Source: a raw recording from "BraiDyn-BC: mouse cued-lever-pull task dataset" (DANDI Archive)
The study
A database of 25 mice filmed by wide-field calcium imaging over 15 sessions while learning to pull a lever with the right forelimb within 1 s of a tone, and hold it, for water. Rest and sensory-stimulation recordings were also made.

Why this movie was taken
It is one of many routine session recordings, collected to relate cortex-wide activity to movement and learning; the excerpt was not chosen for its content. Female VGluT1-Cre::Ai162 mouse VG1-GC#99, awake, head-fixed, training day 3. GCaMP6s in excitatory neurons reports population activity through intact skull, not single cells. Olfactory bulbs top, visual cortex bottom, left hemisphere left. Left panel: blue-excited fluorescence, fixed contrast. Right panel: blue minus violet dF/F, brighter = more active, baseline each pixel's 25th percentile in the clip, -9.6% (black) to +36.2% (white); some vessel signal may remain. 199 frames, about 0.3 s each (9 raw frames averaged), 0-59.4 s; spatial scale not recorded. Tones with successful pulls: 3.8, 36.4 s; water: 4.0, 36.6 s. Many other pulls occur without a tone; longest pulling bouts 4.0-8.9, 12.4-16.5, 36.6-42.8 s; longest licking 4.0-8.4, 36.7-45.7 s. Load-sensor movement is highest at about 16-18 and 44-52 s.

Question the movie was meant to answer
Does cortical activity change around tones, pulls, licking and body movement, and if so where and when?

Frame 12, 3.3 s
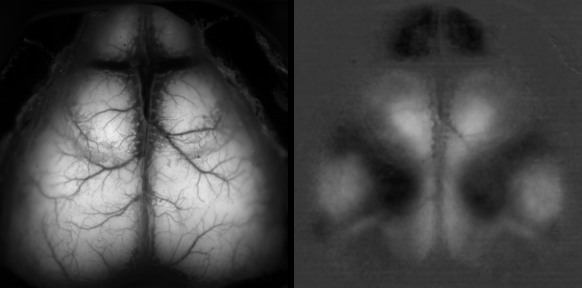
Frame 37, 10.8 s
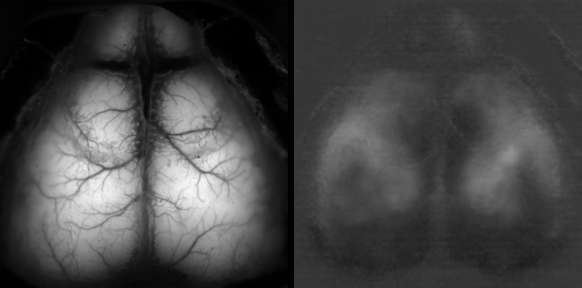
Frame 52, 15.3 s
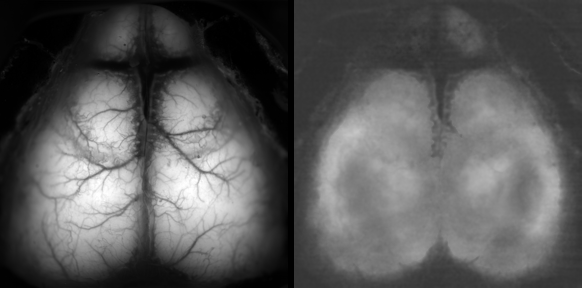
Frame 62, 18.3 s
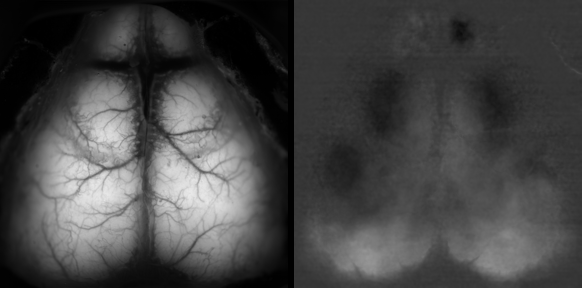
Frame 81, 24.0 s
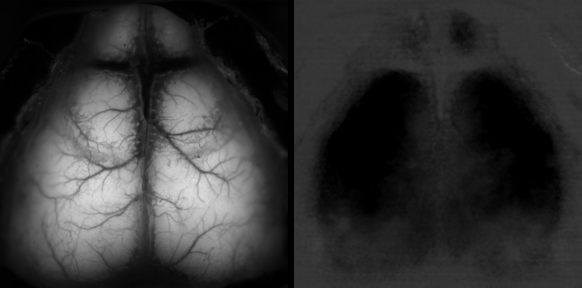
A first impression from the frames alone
The areas excluded during licking are nearly the mirror image of the 3.3 s burst network. Seen: at 3.3 s medial frontal foci and probable barrel patches are bright while limb-trunk cortex is dark. At 4.8, 13.5, 39.0 and 40.5 s well-defined low ovals occupy almost the same medial frontal sites, and barrel cortex is low, while the surrounding sensorimotor cortex is active. The notes call these areas low but do not match the two maps. Established: barrel and frontal whisker motor areas are reciprocally connected. Inference: a whisker network may be disengaged or inhibited during pulling and licking, giving two competing cortical states. The areas may instead simply not be recruited.

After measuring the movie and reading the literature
Whisker-like areas light up before licking, not during
In one mouse, medial frontal cortex and a patch that is probably whisker cortex flared together on a quiet brain a few times, mostly just before licking or lever pulling, and the frontal part was then weaker than the limb area, but in 52 of 53 lick bouts from four mice it was not pushed down to its lowest levels.

Not testable here: whisker movement, inhibition, sessions beyond these excerpts. Cause and mechanism are therefore untested.

What is seen. At 3.3 s two medial frontal spots and two lateral patches rise above quiet cortex (18-20% and 9-10%) while limb-trunk cortex stays low. It is in raw blue signal too, and in the same mouse the day before (r up to 0.82). Of 5 events over r=0.5 in the main clip, 2 have both sites clearly raised. During licking and pulling, medial frontal ovals are low beside bright limb and anterolateral cortex: 15 of 15 bouts in this clip.

How far they oppose. Frontal sites overlap moderately (Dice about 0.6); barrel sites poorly (0.19, 0.40). Maps correlate at -0.34, and -0.07 measured from rest; lick frames are no more negative than shifted data (p=0.29). Medial frontal cortex is below limb cortex in 44 of 53 lick bouts in five awake movies, but also in 58-75% of all frames, so this is not a licking signature by itself.

What it means. Competing states need one set to fall below rest. Limb cortex during the burst is merely at its quiet floor; medial frontal cortex during licking is above quiet, and lies in its own lowest tenth in 1 of 53 bouts. Raw signals correlate positively in 5 of 5 awake movies, and high medial frontal with high limb signal is twice as common as chance in the main clip, though barrel-limb coexistence is at chance on day 2. Negative values need global regression, where random patches do the same. Non-recruitment fits best (about 70%).

What is left. Frontal-barrel co-activation is known and appears in 4 of 5 awake movies here. In this mouse 8 of 9 events end within 0.6 s of a bout onset, yet only 8 of 19 bouts have one. My first significance test was too lenient. Against other times in the same waiting gap, the main clip holds (p=0.001, 4 gaps) but it supplied the template; day 2 does not (p=0.16). Five of 9 events also lie just before a tone, so expectation is open.

Processing. Percentile baseline and clipping make rest look black, and 0.3 s averaging blurs order; neither creates the foci, which are in raw blue. One-minute excerpts limit all counts.

Source. The paper reports secondary motor cortex returning quickly to baseline while limb and mouth areas stay raised; the burst comparison is not in the passages I read.

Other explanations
A. Active inhibition or disengagement of a whisker network during licking: about 8%. For: MF-LT partial correlation -0.21 to -0.85 in 5 of 5 movies; MF in its lowest tenth in 1 of 53 bouts. Against: random distant patches reach about -0.8 after the same regression; MF is above quiet; raw correlations are positive; MF-BC partial only 0.09-0.74. Excitatory-only imaging cannot show inhibition.
B. The burst is arousal, tone or expectation rather than whisking: about 17%. For: 5 of 9 events lie within 1.4 s before a tone (main 3.3, 36.0; day 2 3.6, 8.1, 47.1 s). Against: main 12.0, 27.6 and 31.2 s are 5-24 s from the next tone, day 2 27.3 s is 2 s before; barrel is specifically bright.
C. Haemodynamic, clipping, baseline or averaging artefact: about 5%. Against: seen in raw blue and on two days. Display baseline and clipping do make resting cortex look 'dark'; 0.3 s averaging and GCaMP6s blur order within a bout.

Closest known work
Nearest: PMC5438099 (opened): mouse wide-field GCaMP6 seed maps; M1-barrel correlation about 0.9 without and 0.7 with global regression. Same: frontal-barrel co-activation. Differs: spontaneous activity, no licking or pulling. Left as new: only that in one mouse such bursts appear on quiet cortex, mostly before bouts, and the frontal site is then weak.
PMC5328594 (opened): spikes of single barrel neurons link to bilateral barrel and motor GCaMP signal; no task.
PMC5196025 (opened): whisker motor cortex is active before whisking, and its inactivation reduces whisking; no licking comparison.
PMC8285666 (opened): after a whisker cue, whisker S1/M2 are excited while orofacial cortex is transiently suppressed, then activity spreads before licking. Opposition of whisker and orofacial areas, but cue-driven, in trained delay trials, and it is the orofacial side that falls.
PMC9671502 (opened): wide-field signals seconds before self-initiated lever pulls, mainly limb and motor; no barrel-frontal burst in passages read.
Abstract only: PMC10860602, PMC6859494, PMC13326863.

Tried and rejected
Mirror image by template correlation with shift null: rejected. Suppression below rest: 1 of 53 bouts. Mutual exclusion by joint top quartile: opposite in main, chance for BC-LT on day 2. Barrel hole on the barrel patch: poor. Pre-bout burst with a null that included busy frames (main 0 of 183 shifts, day 2 p=0.005): too easy, replaced; with proper gaps main p=0.001, day 2 p=0.16. 'Ovals are specific to licking': MF is below LT in 75% of all main frames as in lick bouts. Whisker-pad stimulation as identity test: inconclusive (14.0 s evoked r 0.08; 50.1 s evoked 0.20, raw 0.70 but already present at onset; registration 0.90). Negative partial correlations as evidence: random patches match. ROI positions in other mice set by eye; #78 and #52 have only 10 and 3 sustained lick frames.

